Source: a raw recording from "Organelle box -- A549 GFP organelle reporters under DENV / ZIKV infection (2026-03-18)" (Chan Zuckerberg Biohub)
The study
Live A549 human lung adenocarcinoma cells, each well carrying one GFP-tagged organelle marker, are imaged every 6 h on a spinning-disk confocal in two uninfected wells, a Dengue-virus well and a Zika-virus well.

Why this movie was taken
It is one of nine fields with the MAP4 marker from the Zika well (D1), collected as part of a systematic set and not chosen for what it shows; it may be uneventful. Fields of one well may overlap and are not independent replicates. Left panel: GFP-tagged MAP4, a marker for microtubules, as a maximum projection that may not span the cells' whole depth; gamma 0.7, and the brightest parts can saturate. Right panel: label-free phase of the same field, one plane, reconstructed from brightfield. 0.353 µm per pixel. Only 4 frames, at 0, 6, 12 and 18 h after the first; filming began a few hours after virus was added, exact time and dose not given. No channel reports which cells are infected. Cells can move, divide or detach unseen between frames. Contrast is fixed across the related movies; bleaching, drift and focus are not corrected.

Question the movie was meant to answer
Do the MAP4-GFP pattern and the shape, number or phase appearance of the cells change over 18 h in a Zika-virus well, and how does this compare with uninfected and Dengue wells?

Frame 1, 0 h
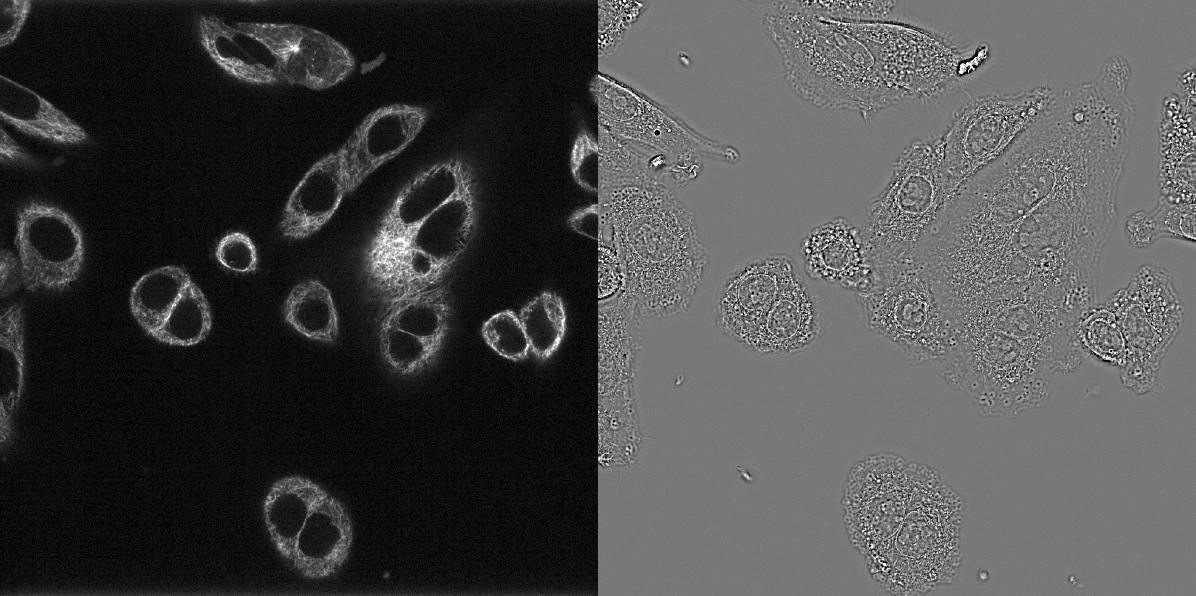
These A549 lung epithelial cells carry GFP-MAP4, a protein that binds along microtubules and stabilises them, so the label reports the tracks that position organelles and carry cargo, and that rebuild into a spindle at division. Zika virus replicates on remodelled ER membranes beside the nucleus; in A549 and neural progenitor cells a microtubule cage has been reported around the nucleus and these clustered sites (PMC13288479). The series asks whether these cells reorganise in this way, or round up and die.

At this point, a few hours after virus was added, most of the cells look to be in interphase, with fine filaments wrapping nuclei that exclude MAP4. Near the top, one cell's filaments radiate from a bright focus, probably its centrosome; diffuse MAP4 fills the place where a nucleus should exclude it and phase shows no clear nuclear outline, so this cell may already be entering mitosis. The large central cell appears multinucleate, with two big nuclear voids, a smaller one that may be a micronucleus, and a dense filament mesh beside them. That mesh resembles a viral cage, but extra centrosomes or simply thicker cytoplasm could produce it, and nothing marks infection. Phase shows this cell's thin, flat margin spreading well beyond the MAP4 signal, perhaps because the projection misses its basal microtubules. Several paired cells or nuclei may be recent division products. Most cells remain spread and attached; a few are compact with refractile granules, so that form is part of the baseline.

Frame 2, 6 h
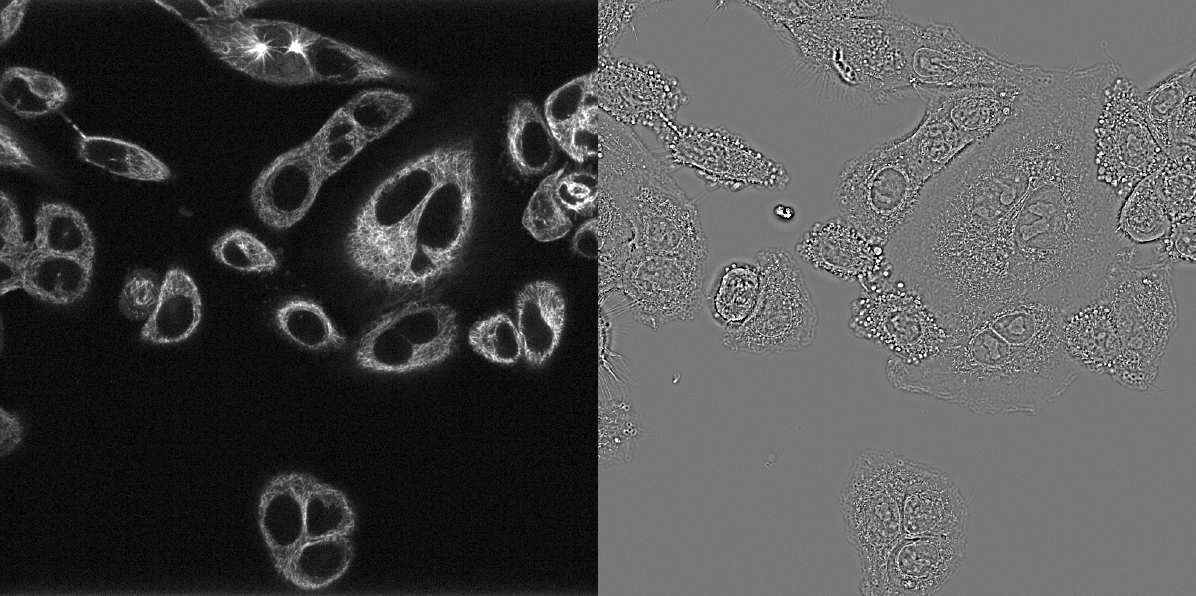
The cells are still cycling and rearranging rather than collapsing. The upper cell that had one bright focus now, if it is the same cell, has two MAP4 asters about 13 µm apart. MAP4 fills the space around them without a clear nuclear void, and phase shows no nuclear outline, so this is probably an early spindle despite the flat shape; an interphase cell with extra centrosomes is less likely. At the upper left, a thin MAP4 thread with a bright spot joins two cells, probably a midbody bridge awaiting abscission. The bottom group has gone from two nuclei to three, each outlined in phase as well as by MAP4, suggesting an unseen division; the pair above the central cell has probably become three likewise.

The central multinucleate cell has spread its microtubule mesh more evenly around its nuclei. This weakens the viral-cage reading of the earlier dense patch.

Several cells are more compact, with refractile granules at their edges in phase, and the left pair includes a tightly rounded, high-contrast cell with a whorled MAP4 mesh. Droplets, vacuoles or blebs could explain the granules; compact granular cells also occur in the uninfected wells, so they are weak evidence of infection. At the right edge, one cell has a bright MAP4 ring nested inside another rim, which could be a cell within a cell or filaments pushed around a vacuole.

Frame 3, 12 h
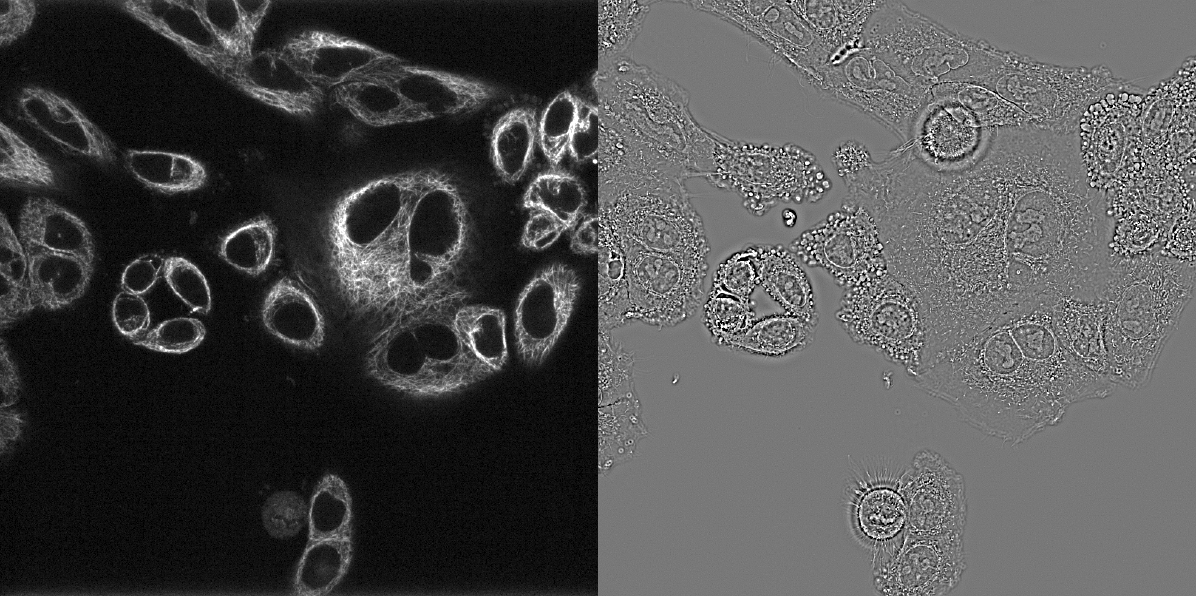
The population is still mostly attached, with some cells rounding. In the bottom group, one cell has become a sphere tethered by radial retraction fibres, probably in mitosis: phase shows an irregular bar across it, and MAP4 has dark gaps near the same place, as expected of condensed chromosomes. Its MAP4 is dim and shows no clear spindle, perhaps because much of the cell lies above the projection; dim tethered spheres occur in an uninfected well too. A second sphere near the upper cells, also tethered, has almost no MAP4 signal, so division is likely but detachment remains possible.

The left pair is now a ring of four MAP4-rimmed profiles around a gap, each with nucleus-like texture in phase. This suggests unseen divisions, though neighbours could have joined; the tightly rounded cell I read as merely rounded at 6 h may have been mitotic. Dark crescents in phase now border some of these profiles, either clefts between cells or early vacuoles. The two asters and the midbody thread are gone, consistent with completed division and abscission but not proof of them; spread cells with deeply lobed nuclei lie near the asters' former place.

The central cell keeps its three nuclear voids and a mesh still densest on one side, though less lopsided than at 0 h. The mesh does not tighten into a cage. Granular, compact cells persist at the right, some with thick microtubule bundles against their nuclei, but similar granular cells in uninfected wells make a virus response doubtful.

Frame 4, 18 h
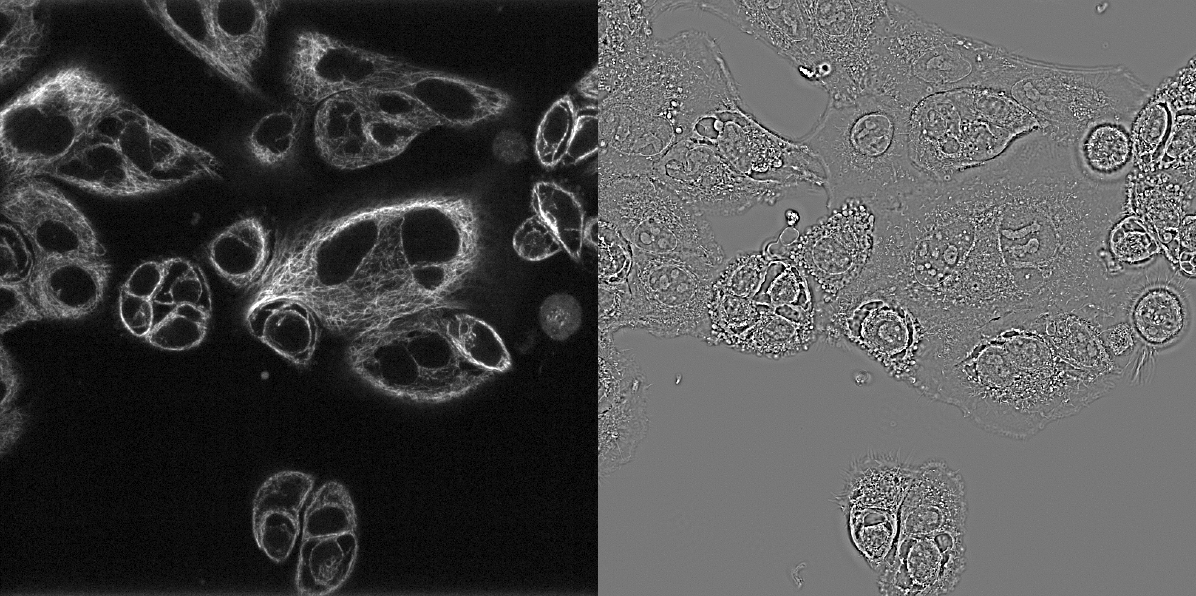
Many cells now contain MAP4-free compartments that do not look like nuclei, the clearest change so far. Below-left of the central cell, a nucleus sits in a filament ring inside a second rim, separated by dark crescents that match smooth, clear spaces in phase. Similar chambers appear in the bottom group, the left ring, the upper-left cell and the right-hand group. The area of such dark phase bands, relative to cell area, roughly doubles since 12 h. The same change appears in another part of this well, but not in the two uninfected fields or the Dengue field compared at this time. These are probably vacuoles pushing microtubules aside. In HeLa cells, fibroblasts and astrocytes, Zika swells ER into large vacuoles before a paraptosis-like death (PMC9555206), but stress, macropinocytosis or cell-in-cell entry could also produce them. MAP4 voids alone can no longer be counted as nuclei, so division counts now need the phase outlines.

Both earlier spheres are gone. The upper site now holds a spread cell or cells with several voids, favouring completed mitosis; the bottom site holds a compact, two-compartment profile still fringed by fine fibres, so its outcome is less clear. At the right, two cells have apparently become new spheres with dim MAP4. One is tethered by retraction fibres and has a central cluster of MAP4 spots, possibly a spindle; division or death remains possible.

The central cell's mesh stretches sideways and bundles along its upper edge, still without a cage.

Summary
MAP4 binds along microtubules, so its pattern follows the tracks that shape these cells and form their spindles. At 0 h, most cells appeared to be in interphase, with filaments wrapping MAP4-free nuclei; a large central cell looked multinucleate. By 6 h, a cell near the top, possibly the one with a single focus before, had two bright asters about 13 µm apart and no clear nucleus, and a probable midbody thread joined two cells. More cells were compact with refractile granules. At 12 h, two tethered cells were spherical with little MAP4 signal, one with a chromosome-like bar. By 18 h, the upper sphere's site held spread cells, favouring mitosis, the lower site held a compact two-compartment profile, and two new spheres had appeared at the right. Meanwhile, MAP4-free compartments that did not look like nuclei had become prominent in many cells, with filaments bent into rims around them. These are probably vacuoles; crescents at 12 h and a nested profile at 6 h suggest some began earlier. The central cell kept its voids as its mesh stretched and bundled, and most cells stayed attached.

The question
This movie answers the question partly. MAP4 pattern, shape and phase appearance do change: spheres come and go at 12 and 18 h, and probable vacuoles with displaced microtubules become clear at 18 h. No convincing perinuclear cage forms, although one has been reported in Zika-infected A549 cells (PMC13288479). Cell number probably rises locally, but division, migration and vacuoles mistaken for nuclei prevent a reliable count, and there is no obvious mass loss.

The related fields sharpen the comparison. Dark, clear-edged bands in phase, scored the same way relative to cell area, rise about fourfold here from 0 to 18 h and about as much in another part of the Zika well (two overlapping fields). At 18 h they are four to five times more abundant than in one field from each uninfected well and one Dengue field, where they do not rise. The score also catches cell edges and spheres, but the images show the same contrast. Compact granular cells, dim mitotic spheres and nested MAP4 rings without clear spaces also occur outside the Zika well, so they are not specific. The late clear compartments are therefore the best candidate for a Zika effect. One well per virus, few fields and no infection marker mean that a well effect cannot be excluded.

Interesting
1. Some cells at 18 h, clearest below-left of the central cell, have a nucleus inside a filament ring, a clear crescent and an outer rim. Besides vacuolation, one cell may have entered another (entosis), which dividing, adherent cancer cells can do without infection (PMC5505699). The nested architecture is clear, its cause uncertain. Z-stacks with membrane, ER and nuclear labels plus viral antigen staining would separate these, and dextran uptake would test macropinocytosis.

2. The two asters at 6 h sit in a cell still flat in phase. They are probably spindle poles in early mitosis, since no nuclear void or outline remains and a flat cell with a spindle also occurs in an uninfected field; extra centrosomes in interphase are less likely. If the single-focus cell at 0 h is the same one, which also lacked a clear void, its mitosis may be prolonged. Centrin and DNA labels with five-minute imaging would decide.

3. The central cell apparently keeps its nuclear voids for 18 h without visibly dividing while its microtubules reorganise. It may be a polyploid cell that failed cytokinesis, or a fusion product; its origin predates filming. I am fairly confident that it is multinucleate. DNA and membrane labels would check this, and longer tracking with mixed-colour cells would separate fusion from failed division.

